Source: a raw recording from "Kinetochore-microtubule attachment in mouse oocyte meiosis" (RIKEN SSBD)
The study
The authors follow chromosomes and kinetochores in live mouse oocytes during meiosis I, and ask how the stability of kinetochore-microtubule attachments is regulated, including the role of Aurora B/C kinase.

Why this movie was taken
It belongs to a set in which the Aurora B/C inhibitor AZD1152 is said to have been added 3 h after nuclear envelope breakdown. The frame of addition and the stage at the first frame are not recorded, and the set may include untreated controls, so treatment of this oocyte is not certain. Left: confocal fluorescence, maximum projection of 17 planes 1.5 µm apart; green, mEGFP-CENP-C (kinetochores); magenta, H2B-mCherry (chromosomes). Right: transmitted light, middle plane only. Field 30 µm, 0.119 µm per pixel; 150 frames about 5.14 min apart, 0 to 766.5 min. Seventeen frames are missing and black. Whole-field jumps are probably microscope re-centring. Images are smoothed, gamma 0.8, fixed contrast, bleaching uncorrected; depth is lost in the projection, and microtubules are not labelled. The recording was not selected for its content and may be uneventful.

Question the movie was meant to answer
How do the chromosomes and their kinetochores move and become arranged over time in an oocyte from this inhibitor set?

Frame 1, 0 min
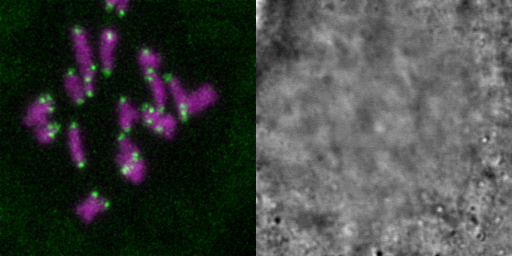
This is a mouse oocyte in meiosis I, when homologous chromosomes must be pulled apart while sister chromatids stay together. Each of its 20 bivalents is a pair of homologs held by crossovers and cohesin. Mouse centromeres lie at chromosome ends, and each homolog's two sister kinetochores normally act as one unit, so a bioriented bivalent carries CENP-C at opposite tips. The oocyte lacks centrioles and builds its spindle from many microtubule-organizing centres, so early attachments are often wrong. Aurora B/C phosphorylates kinetochore proteins to release faulty attachments; as its activity at kinetochores falls, attachments stabilize. Inhibiting it, if this oocyte was treated, asks what happens when release is weakened.

The oocyte now looks like prometaphase I: its bivalents are condensed and separate but scattered over most of the field, with no metaphase plate. Several are rods about 4–5 µm long with CENP-C at both tips and roughly parallel long axes, suggesting that microtubules already pull their homologs toward opposite poles. Others, at the periphery, are compact with kinetochores clustered on one side, so they may be unattached or tied to one pole, although projection can hide their orientation. The granule-poor cytoplasm around them probably contains the unlabelled spindle.

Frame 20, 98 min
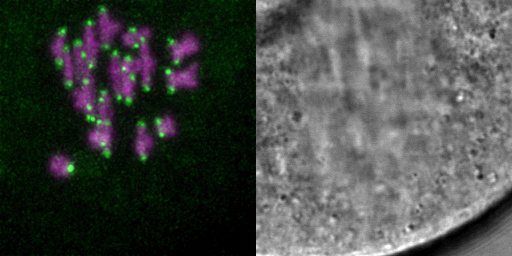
The spindle has aligned most bivalents but has not gathered them at its equator. By 15–31 min the rods share one axis and several are stretched to about 6–7 µm, with CENP-C at both tips, so microtubules probably pull the homologs toward opposite poles while crossovers and cohesin resist. By 98 min the chromosomes are more compactly grouped and many rods look shorter, either because tension fell or because they tilted. They remain staggered along the axis, so biorientation has outpaced congression.

One bivalent stays apart from 15 to 98 min, its kinetochores clustered on the side facing the others. It is probably tied to one pole or unattached; weak Aurora B/C correction could explain this persistence, but so could ordinary slow prometaphase.

My earlier reading of the compact peripheral bivalents was too narrow: two now point their arms outward, with CENP-C pairs spaced along the spindle axis, suggesting bipolar attachment at the spindle's surface.

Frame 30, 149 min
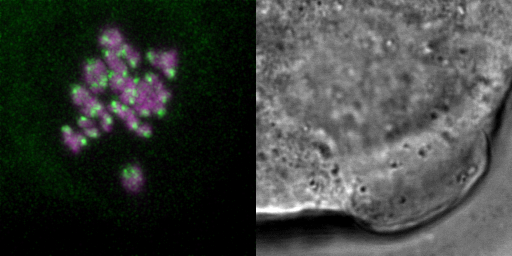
The spindle has now congressed most bivalents, and the cortex is beginning to respond to it. From 108 to 134 min the staggered rods slid into a band across their shared axis, with CENP-C facing both poles, as expected if opposing kinetochore pulls and arm-directed forces balance near the equator.

One bivalent did not join. It lay beside the edge of the band until 123 min, then within about 11 min moved several µm toward the cortical side. Its paired kinetochores now face the band and its arms the cortex. That fast move favours attachment to one pole over no attachment, perhaps with the bivalent carried just behind that pole.

Between 139 and 149 min the cortex nearest this pole bulged out over a granule-poor layer, which could be an early step of polar body protrusion or a bleb. Many rods look shorter, but CENP-C still caps both ends of many of them and there are no two separating sets. The homologs therefore still seem paired, and tilting of the rods explains the shortening better than cohesin loss. If the oocyte goes on to divide from this state, the checkpoint will have tolerated a misaligned bivalent, which weakened Aurora B/C activity could favour.

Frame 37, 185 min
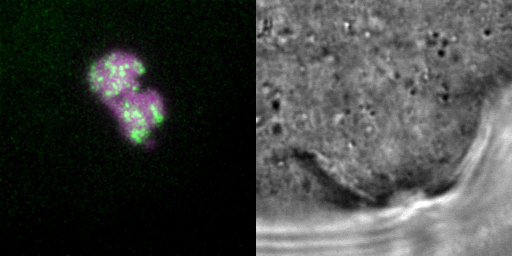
The oocyte has entered anaphase I, but its two chromosome sets part only a little and stay joined. At 154–159 min the bivalents were still long, roughly parallel rods with CENP-C at both tips. The cortical bulge was out of view by 159–165 min and back by 170 min; a single imaged plane cannot tell retraction from a change of angle. The outlying bivalent drew back and by 165 min lay at the cortical end of the mass, so it had returned just as separation began.

By 165 min CENP-C lay mainly toward two ends of a mass about 16 µm long including the former outlier, and by 175 min it formed two compact groups. Separase has probably cleaved arm cohesin, freeing homologs to move poleward. In projection the two CENP-C groups were already about 7 µm apart at 165–170 min and did not move farther: about 6 µm at 175 min and 5 µm at 185 min. Weak anaphase elongation of the spindle would explain this, although tilt can shorten the distance.

The cortical bulge with a constricted base at 175 min fits polar body extrusion; by 185 min it is broad and low, with a fold still indenting one side. At 180 min one round mass shows, probably the spindle end-on or one set out of range. At 185 min H2B still joins the two lobes: lagging chromatin or failed segregation, or overlap in a tilted spindle.

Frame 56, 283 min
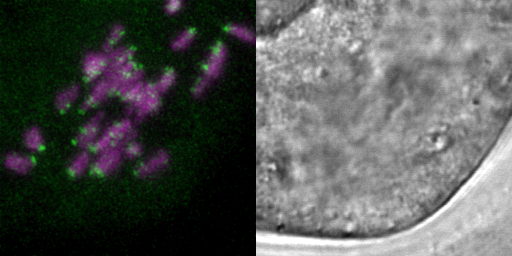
The oocyte has aborted polar body extrusion: both chromosome sets have come back together in one cytoplasm and then dispersed, still condensed. At 190–211 min the lobes were two parallel plates with a cleft between them, their centres closing from about 6 to 4.5 µm, while the furrow disappeared and the cortex smoothed. By 216 min they had merged into one mass about 10 µm wide. Both sets can be followed into this mass, apart from the ambiguous 180 min view, so neither seems to have left in a polar body. In other mouse oocytes, loss of Aurora B/C activity likewise lets polar body extrusion start and then retract, as reported also for AZD1152 [PMC3937256]; this fits treatment of the present oocyte without proving it.

From 221–226 min single chromosomes stuck out of the mass, from 237 min the rest spread apart, and by 268 min many lay nearly parallel over about 22 µm, suggesting that a spindle pulls them along an axis without congressing them. Several separate short rods, about 3 µm long, carry CENP-C at one end only, as expected for single homologs, so at least some bivalents came apart. Without a partner homolog, stable opposing pulls require the sister kinetochores to face opposite poles. By 283 min the chromosomes remain scattered, with outliers on both sides and no plate, perhaps in a disordered meiosis II-like state.

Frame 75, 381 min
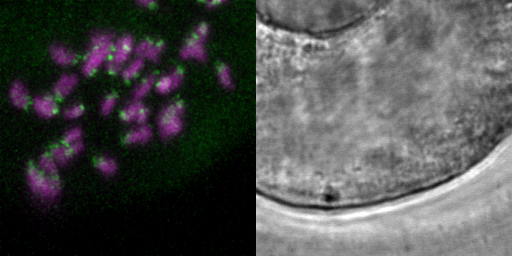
The oocyte is still in an M-phase-like state, and its chromosomes have dispersed further instead of forming a plate. The central cluster persists at 298 min, then loosens by 314 min. At 329 min many rods again lie roughly parallel across nearly the whole field, but by 381 min their orientations are mixed. Probably a broad, disorganized spindle still moves them without holding an equator.

The looser spread now resolves more than 20 bodies. Many are short and carry CENP-C, often as a close pair, at one end, as expected for single homologs with sisters still joined. The chromosomes also cover about as much projected area as the 20 bivalents did early on, rather than half of it. Together these favour bivalent separation with both homolog sets kept in this cell. Several peripheral chromosomes keep their kinetochores inward and arms outward, consistent with microtubules inside holding kinetochores while arms are pushed out.

The rounded, membrane-bounded body now well in view is probably not a polar body. A dark curved edge like its border already showed beside the chromosomes at 36–98 min, before anaphase, and other oocytes of this set carry a similar body embedded in their cytoplasm from the first frame. A vacuole or a droplet left by injection is more likely. Weakened Aurora B/C activity could contribute to the disorder, but no known untreated oocyte is available for comparison.

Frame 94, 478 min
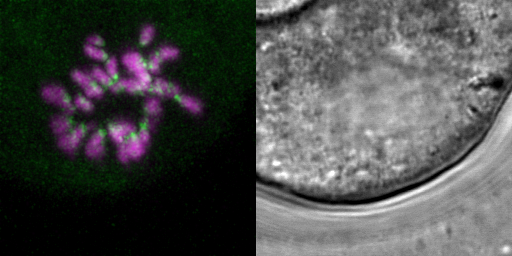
The oocyte remains M-phase-arrested or delayed: its chromosomes stay condensed and are repeatedly rearranged without forming a plate or two separating sets. They were scattered across nearly the whole field at 396 min, lay within about 17 µm at 412 min, opened into rings around a gap at 427–437 min, then loosened again by 448 min. Spindle reshaping could explain this, but so could its rotation relative to the projection.

Roughly 30 bodies and 80–90 CENP-C spots can be distinguished at 396 min. A completed first division would leave 20 dyads with at most 40 sister kinetochores, so both homolog sets have probably been retained, although some sister separation could raise the number of bodies.

By 478 min many chromosomes form an irregular rosette around a chromosome-poor centre, with CENP-C inward and arms outward. Microtubules inside probably hold the kinetochores while polar ejection forces push the arms out. This could be a spindle seen nearly end-on or chromosomes tied to a shared pole; unlabelled microtubules leave both open. Losing the partner homolog does not by itself explain one-sided attachment. In other mouse oocytes, univalents still in a meiosis I state cannot attach stably and are pulled from pole to pole, but dyads made by separase normally turn their sister kinetochores to opposite poles [PMC8629431]. Either that conversion failed here, or attachments are not being corrected, as weak Aurora B/C activity would predict.

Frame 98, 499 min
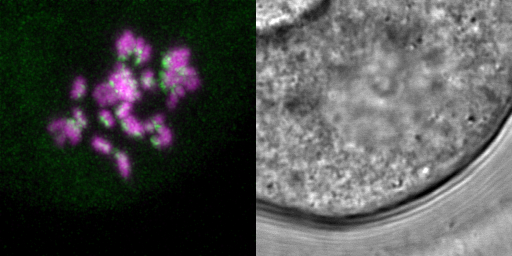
The chromosomes are still condensed and not segregating, but the kinetochores have exchanged one shared centre for several local ones. The rosette loosened within about 5 min. By 489–494 min its members formed smaller arcs, including one around a gap a few µm wide on the cortical side, with CENP-C inward and arms outward; a column of chromosomes separated this arc from another group. By 499 min the arcs had become separate clumps across about 18 µm, much the same spread as before. In the largest, CENP-C lines the inner face for about 5 µm, as if several chromosomes were pulled together toward the same place.

This weakens my reading of a single spindle seen end-on. Several microtubule foci, perhaps from dispersed organizing centres, would fit better, although a tilting, irregular spindle remains possible. Rearrangement within minutes argues for active microtubule forces. Kinetochores facing the same way without a plate fit single homologs held from one side, whether because their sisters never turned to opposite poles or because wrong attachments are not being released.

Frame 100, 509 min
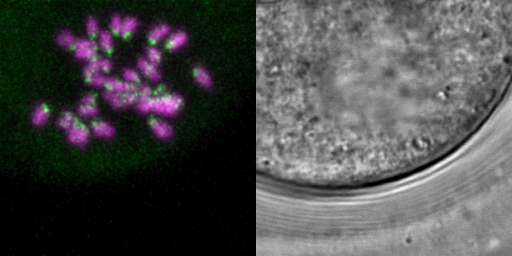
The kinetochores have lost their tight local grouping, and the still-condensed chromosomes have opened out again without segregating. Within about 5 min the clumps at 499 min resolved into many separate bodies, so those clumps were brief gatherings or partly overlap in projection, weaker evidence for stable microtubule foci than I suggested.

By 509 min the chromosomes span about 21 µm. Most outer ones are short rods with CENP-C at the inner end and arms outward, again as expected if microtubules inside hold the kinetochores while arms are pushed out. Several surround a gap a few µm wide, probably filled with microtubules or a pole. Other chromosomes form an irregular band about 11 µm long beside it. This could be partial congression, but CENP-C is scattered through the band rather than lining two opposite faces, so it does not show biorientation.

More than 20 bodies remain distinguishable, many with paired CENP-C at one end, so separated homologs with joined sisters still fit, and they are not settling on an equator.

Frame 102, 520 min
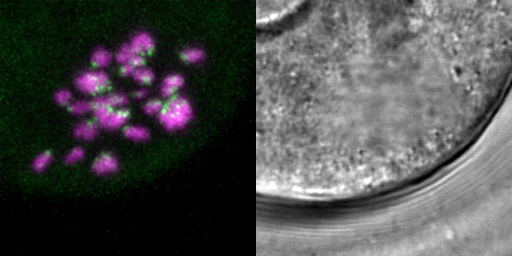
The chromosomes have begun to bunch again without forming a plate, so the band at 509 min was not lasting congression. By 514 min it had broken into groups; the group nearest the cortex was a row about 5 µm long with CENP-C along its inner edge. By 520 min that row had become a rounded clump about 4 µm wide, with its brightest CENP-C gathered at the inner corner and H2B bulging toward the cortex. Microtubules probably drew several kinetochores toward a shared site while the arms stayed outside, although a row turning end-on would look similar.

Two other clumps also carry CENP-C on one side, which partly revives the idea of temporary local foci. The overall spread remains over 20 µm, and several outer chromosomes still point their kinetochores inward. Fewer bodies are distinguishable, but overlap or movement out of range explains that better than loss. The chromosomes remain condensed, without anaphase, as expected if attachments form but do not establish stable biorientation.

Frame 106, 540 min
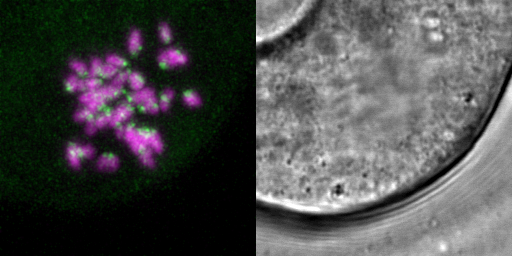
The oocyte is now holding one group of chromosomes together while the rest regroup, still condensed and without a plate or anaphase. The clump nearest the cortex persisted for 20 min. At 525 min arms began to project from it toward the cortex, and by 530 min it formed a fan about 5 µm wide, with CENP-C capping its inner face. Several kinetochores are therefore probably held toward a shared site on the cell-interior side while their arms are pushed outward. This persistence favours a real local microtubule focus over a row merely turning end-on, my alternative at 520 min.

The other chromosomes formed a crescent beside a chromosome-poor gap at 530 min, then parallel rods at 535 min, and by 540 min a crowded group about 12 µm across, with several outliers. CENP-C is scattered through this group, so it has gathered without showing biorientation. One arched body at 530 min carried CENP-C at both ends; it could be a surviving bivalent, but two overlapping univalents would look similar.

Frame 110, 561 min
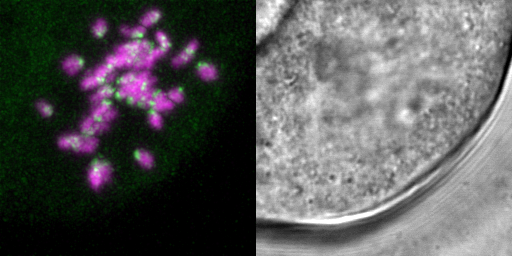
The oocyte has dismantled the cortical focus and is still shuffling condensed chromosomes without segregating them. At 545 min the fan kept CENP-C along its inner face while two bodies separated on its cortical side; by 550 min only smaller, separate bodies remained there. Whatever held those kinetochores together for nearly half an hour was therefore real but temporary, probably a microtubule focus that dispersed or merged with others.

The remaining chromosomes stayed crowded at 550–556 min, then by 561 min resolved into a long oblique strand and a central clump beside it, bordering a chromosome-poor space about 5 µm wide. This is not convincing anaphase: CENP-C does not lead two sets toward opposite poles. Instead, it dots the clump's edge facing that space, where microtubules may be concentrated, and most outliers still point kinetochores inward and arms outward. The whole array still spans about 20 µm, as expected if single homologs keep attaching from one side without settling on an equator.

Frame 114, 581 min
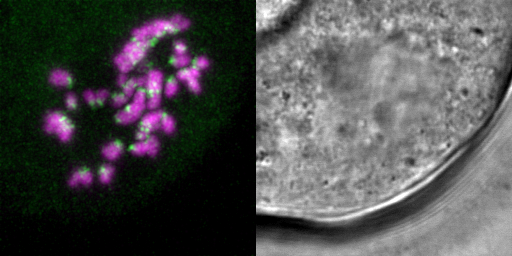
The oocyte is still rearranging condensed chromosomes around transient attachment sites, without an equator or anaphase. The long strand at 561 min broke into clumps within about 5 min. The central clump lasted until 571 min, then opened into a chain of smaller bodies by 576 min. Meanwhile, several separate rods on the far side of the chromosome-poor space drew into a clump by 576 min and kept CENP-C on its inner side at 581 min, probably held at another local microtubule focus.

By 581 min a new arc about 10 µm long borders one side of the array, with some CENP-C along its inner edge, while the opposite outliers still point kinetochores inward. This is not a metaphase plate, because two opposed kinetochore faces are missing.

Two central rods carry CENP-C near mid-length rather than at a tip. They could be univalents with sister arms splayed apart, perhaps under opposing sister pulls, or chromosomes meeting kinetochore to kinetochore. Either way, any biorientation is local and has not organized the whole set.

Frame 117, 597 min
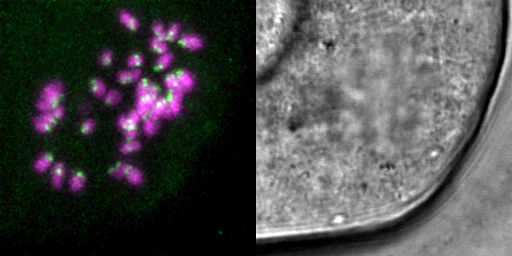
The oocyte has again dissolved one chromosome grouping and built others, so the arc at 581 min was not a forming equator. It broke into clumps within about 5 min, and by 597 min mostly separate short rods occupied that side. Several carry a close CENP-C pair at one end, as expected for univalents whose sisters remain joined. Meanwhile, chromosomes on the cortical side gathered into an irregular mass about 10 µm long, with CENP-C scattered through it rather than along two opposed faces. The mid-length CENP-C rods can no longer be followed within it, so they did not seed a visible plate.

The clump across the chromosome-poor space was steadier: from 581 to 597 min it kept CENP-C on its inward face while growing into a column about 6 µm long. Three neighbouring rods also point kinetochores inward. Microtubules in the interior probably still hold these kinetochores from one side, while the more central chromosomes change partners. The chromosomes remain condensed, without anaphase.

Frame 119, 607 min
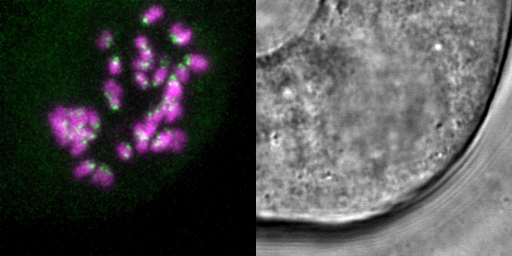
The oocyte keeps pulling kinetochores toward interior sites, and the group across the chromosome-poor space is the clearest case. By 602 min this group was a bent column about 8 µm long with CENP-C lining its inward face, and at least one neighbouring rod had apparently joined its end. Within about 5 min it became a rounded clump about 6 µm across, with CENP-C spread through it but several bright kinetochores still on the inward edge. Microtubules may have drawn the column together, or it may have turned its kinetochore face toward the viewer; the projection cannot separate these.

The cortical-side mass meanwhile thinned into an oblique strand about 10 µm long, with CENP-C dotted along it, partly on the edge facing the clump. The two groups do not make this anaphase: poleward-moving chromosomes would lead with their kinetochores, whereas many here face the shared gap. Nor does the strand show two opposed kinetochore rows, so stable biorientation remains undemonstrated.

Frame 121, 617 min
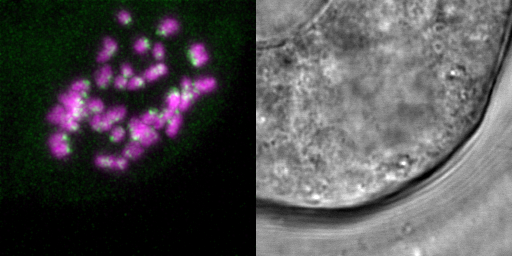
The oocyte still holds kinetochores from one side in the group across the chromosome-poor space, but that group has loosened and is exchanging partners. By 617 min the rounded clump was again a column, about 6–7 µm long, with many CENP-C spots on its inward face. This quick return favours turning over lasting compaction at 607 min, although a brief pull that relaxed is possible. Several bodies now lie between the column and the cortical-side strand; some probably came from the clump's inner side, but identities are lost in the overlap.

The cortical-side strand persists and, with neighbours, extends about 17 µm. Another loose row has gathered opposite it by 612 min, leaving a gap about 3 µm wide. This gap may hold microtubules. CENP-C is mixed within both rows, so they are neither a metaphase plate nor two anaphase sets. The chromosomes remain condensed, and many short ones carry CENP-C toward one end, as expected if single homologs keep making attachments that do not organize a shared equator.

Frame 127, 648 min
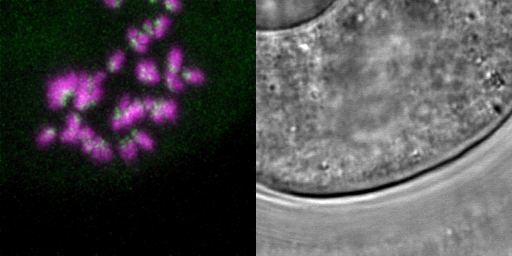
The oocyte has dissolved the two rows seen at 617 min but still holds one group of kinetochores from one side, with no plate or anaphase. The cortical-side strand first thickened at 622 min, then by 633 min its place was taken by a loose arc of separate bodies. Several had CENP-C on the inner edge, as expected if microtubules inside pull kinetochores while arms are pushed out. The gap between the rows therefore did not mark a lasting spindle axis.

The group across the chromosome-poor space has outlasted these rearrangements, although its members may be changing. It was compact at 633 min and about 7 µm wide by 643 min. At 648 min CENP-C lines a notch in its inner side, with H2B bulging outward, which favours a local microtubule focus there, perhaps a persistent pole.

Elsewhere the still-condensed chromosomes have spread again into small clusters and single bodies. Some now lie at the field's edge, so fewer visible bodies need not mean loss.

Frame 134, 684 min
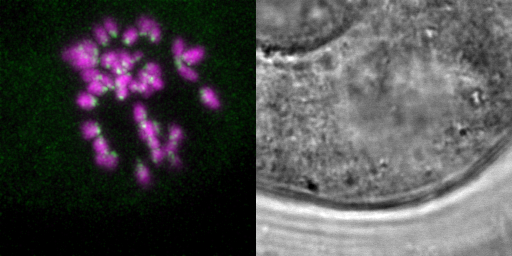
The oocyte is still reshuffling condensed chromosomes around the spindle interior, and its most durable group has now partly merged with others. Until 669 min that group kept CENP-C on its inward edge, even as its outline lengthened to about 6 µm, as expected for kinetochores held from one side. By 674–679 min neighbours had joined it in a mass about 12 µm across with CENP-C throughout, which opened into smaller clusters within 5 min. A clump about 4 µm wide remains at its outer end, possibly the same group, but overlap makes its identity uncertain. A lasting pole there is less secure than I suggested at 648 min.

Cortical-side chromosomes went from a loose ring at 679 min to short columns by 684 min. CENP-C dots the longest, about 7 µm, without forming opposed faces. Several far-side rods still point kinetochores inward. The array, occupying granule-poor cytoplasm that probably contains the spindle, shows neither plate nor anaphase, consistent with single homologs changing attachments without stable biorientation.

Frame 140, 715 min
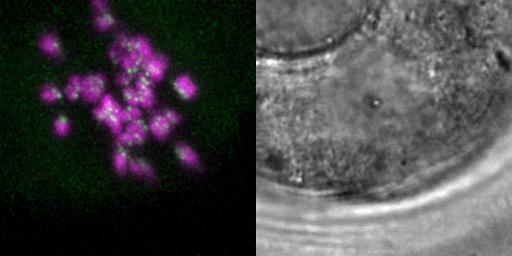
The oocyte has drawn many of its condensed chromosomes toward the spindle interior, but still without a plate or anaphase. The short columns of 684 min resolved within about 5 min into separate bodies, many with CENP-C on the inward side, so they were only brief alignments or overlaps. A chromosome-poor space remained open at 700 min, narrowed by 710 min, and by 715 min an irregular mass about 13 µm long and 5 µm wide had taken its place.

This mass resembles a plate seen edge-on, but its CENP-C spots lie largely along the middle instead of in two opposed rows. Single chromosomes on both sides mostly point kinetochores toward the mass and arms away. Microtubules probably pull kinetochores inward while arms are pushed out, perhaps around merged foci, although spindle rotation could also close the gap in projection.

The formerly durable clump kept inward CENP-C at 689 min but is no longer distinguishable by 710 min, arguing against a permanent pole there.

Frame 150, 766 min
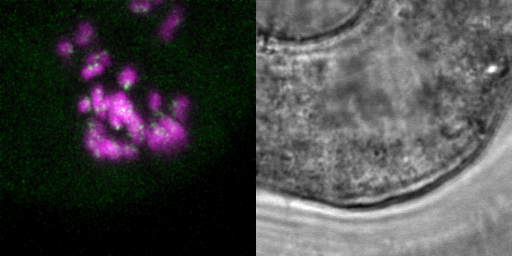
The oocyte ends the recording still M-phase-like, cycling condensed chromosomes through temporary groupings without a stable plate or a second division. The interior mass at 715 min shed its cortical part by 720 min, kept a compact core until 725 min, and by 731 min had given way to a loose ring around a gap, so neither a plate nor a lasting merged focus had formed.

From 736–741 min a row gathered within a few µm of the cortex and by 751–756 min became a crescent about 10 µm long, with CENP-C toward its inner edge and H2B bulging outward. Microtubules in the enclosed space probably held these kinetochores from one side. The nearby cortex curved outward slightly, but no polar body formed. By 766 min the crescent had split into a short row and a clump, farther from the cortex, with an oblique column beside them.

Chromosomes on the far side stayed dispersed, some at the field's edge. Single homologs held from one side still fit best. In a normal meiosis II, joined sisters would biorient on a plate, so being unpaired is not a full explanation; weak correction by Aurora B/C or sister kinetochores that never separated could both prevent it, and this movie alone cannot choose between them.

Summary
In meiosis I, microtubules pull paired homologs toward opposite poles while crossovers and cohesin resist; separase then lets the homologs part. This oocyte began with condensed, scattered bivalents, several already carrying CENP-C at both tips (0 min). It gathered most of them into a band by 108–134 min, though one lay outside it and returned only by 165 min. At 165–175 min CENP-C formed two groups about 6–7 µm apart, which is anaphase I, and a cortical bulge began polar body extrusion. The bulge then retracted, the two sets closed from about 6 to 4.5 µm by 211 min, and they merged into one mass by 216 min.

From about 226–237 min the chromosomes dispersed, still condensed. Many were now short rods with CENP-C at one end, as expected for separated homologs. For about 530 min they regrouped into clumps, rows, rings and rosettes, often with kinetochores inward and arms outward. No stable plate or second division followed. Microtubules probably kept pulling from within the array, without establishing shared biorientation.

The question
The movie answers this partly. It shows the arrangement clearly: near-congression at 108–134 min, segregation with failed polar body extrusion at 165–211 min, rejoining by 216 min, then repeated rearrangement without a plate (381, 540, 607 and 766 min). Paired tip kinetochores gave way to mostly one-sided ones.

It does not establish the cause. Three other oocytes of the set also started anaphase at about 155–180 min, gathered their chromosomes again and later scattered them; in two the bulge could be seen to retract. Loss of Aurora B/C activity, including with AZD1152, is known to make mouse oocytes start and then retract the polar body [PMC3937256], so inhibition is a good candidate. But treatment is not recorded oocyte by oocyte, and no known untreated oocyte is available. Microtubules are unlabelled, so attachments are inferred. Projection, overlap and chromosomes at the field's edge prevent reliable tracking or counting, and 180 min is especially ambiguous.

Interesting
1. Both homolog sets probably stayed in one oocyte. The two lobes can be followed back into one mass, and at 396 min about 30 bodies and 80–90 CENP-C spots exceed the 20 dyads and 40 sister kinetochores expected after a normal division. Confidence is fairly high. Three-dimensional tracking, chromosome spreads and whole-oocyte membrane imaging would test it. The rounded body beside the chromosomes is probably not a polar body: an edge like its border shows before anaphase, and other oocytes carry a similar one inside the cytoplasm from the start.

2. Kinetochores shared temporary gathering sites. The near-cortical group lasted about 30 min (514–545 min); another kept CENP-C inward, with changing outline, from about 581 to 669 min. Dispersed organizing centres may form short-lived poles. Confidence is moderate for the gatherings, low for the cause. Imaging tubulin and pericentrin, with cold-stable microtubule assays, would test it.

3. Separated homologs did not settle on a plate. After separase acts in meiosis I, joined sisters normally turn to opposite poles, whereas univalents still in a meiosis I state do not [PMC8629431]. Either sister kinetochores stayed fused here or wrong attachments were not corrected. Confidence is moderate that biorientation failed, low for which reason. Measuring sister kinetochore spacing, staining centromeric REC8 and washing out the inhibitor would decide.

